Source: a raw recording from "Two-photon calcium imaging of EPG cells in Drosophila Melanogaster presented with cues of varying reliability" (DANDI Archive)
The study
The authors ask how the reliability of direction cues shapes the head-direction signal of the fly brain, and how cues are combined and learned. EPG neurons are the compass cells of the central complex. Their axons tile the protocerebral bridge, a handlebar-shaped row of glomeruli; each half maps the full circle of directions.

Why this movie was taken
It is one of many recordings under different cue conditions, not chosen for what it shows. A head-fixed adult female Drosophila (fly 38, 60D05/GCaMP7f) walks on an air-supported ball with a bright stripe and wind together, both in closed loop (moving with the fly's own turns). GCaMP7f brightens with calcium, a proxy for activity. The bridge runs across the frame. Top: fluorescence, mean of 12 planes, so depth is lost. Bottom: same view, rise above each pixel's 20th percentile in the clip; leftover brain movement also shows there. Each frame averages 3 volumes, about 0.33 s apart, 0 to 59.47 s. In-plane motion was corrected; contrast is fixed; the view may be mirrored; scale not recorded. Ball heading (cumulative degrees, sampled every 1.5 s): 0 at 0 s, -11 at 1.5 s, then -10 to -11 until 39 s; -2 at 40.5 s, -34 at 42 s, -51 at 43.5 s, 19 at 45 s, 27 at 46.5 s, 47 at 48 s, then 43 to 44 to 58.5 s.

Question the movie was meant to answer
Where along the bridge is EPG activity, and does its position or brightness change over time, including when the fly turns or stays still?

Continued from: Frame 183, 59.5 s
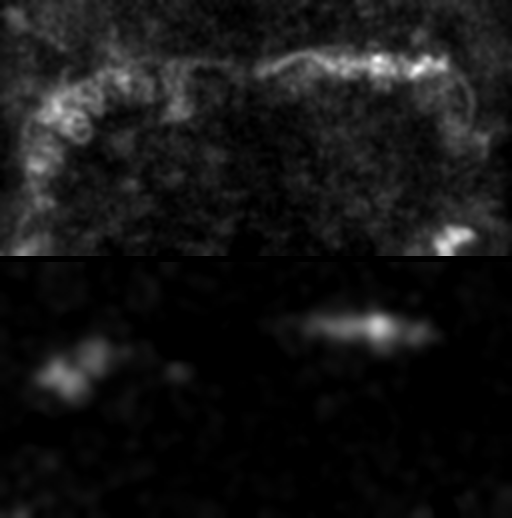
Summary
EPG neurons hold heading as one activity bump, known from other work to form in the ellipsoid-body ring, and their axons copy it into both halves of the bridge with a small offset between sides [PMC9477501]. GCaMP7f begins in paired glomeruli, inner in one half and outermost in the other (0 s). It fades to near baseline by about 8 s as the fly stops turning. Weak paired bumps return near the same place around 15.4, 28.4 and 33–35 s without recorded turning. As turning begins, the bump strengthens about fourfold within a second, half to one glomerulus from its first place (40.2 s). Both copies then move one way along the row (42.2 s), swing back (43.5–44.4 s), pass the old position (45.1 s) and settle about three glomeruli from their pre-turn places by 48.4 s. Wrapping round the ends fits two offset circular maps. The bump then holds its place to 59.5 s while its strength varies. Turning signals and moving cues probably rotate it, recurrent excitation and steady cues hold it, and movement or arousal sets its strength.

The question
The movie answers it clearly for where and whether activity changes, and only partly for why. Activity is a paired local bump that changes in both position and brightness. It stays put but fades during the first pause (0–7.8 s), revives weakly in place (15.4, 28.4, 33–35 s), moves during turning (42.2–48.4 s) and keeps its new place during the last pause (50.0–59.5 s). Its net shift, near 140 degrees, is well beyond the 54 degrees the ball turned, so position does not simply read out ball heading here. Heading sampled every 1.5 s is too coarse to fix lag or gain. With stripe and wind always together, the movie cannot separate either cue from internal memory. The percentile baseline could also hide a weak bump during the long first pause.

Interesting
1. The bump's strength rises and falls while its place is kept. This could mean that arousal or small movements set gain separately from stored direction; in other flies bump amplitude is higher at higher rotational speed [PMC9729112]. I am moderately sure of the pattern, though slight brain motion may contribute, and the patch below the bridge brightens with the strong bump rather than staying steady. Filming the legs and all ball axes, then repeating pauses without cues, would test drive and memory.

2. The bump nearly vanishes in the first pause but lasts 11 seconds in the second. Recent strong turning might leave the ring more excitable, or arousal might differ. I have low confidence, because the baseline favours the second heading. A baseline from a longer recording covering all headings, with many pauses sorted by preceding movement, would test this.

3. The bump moves about three glomeruli, near 140 degrees, for a net turn near 54, and much of that happens between 45 and 46.5 s while sampled heading changes by only 8. It then stays there for 11 seconds, so calcium lag cannot explain it. The ring might overshoot, the compass might re-anchor to the cues at a new offset, or the ball record might understate the turn. I am fairly sure of the excess but not its cause: rough fits to comparison recordings gave bump travel below ball travel in a later stripe-only session of this fly, and about 1.6 times it in another fly with both cues. Fitting the bump's phase against full-rate heading and cue position over many turns, with and without cues, would test this.

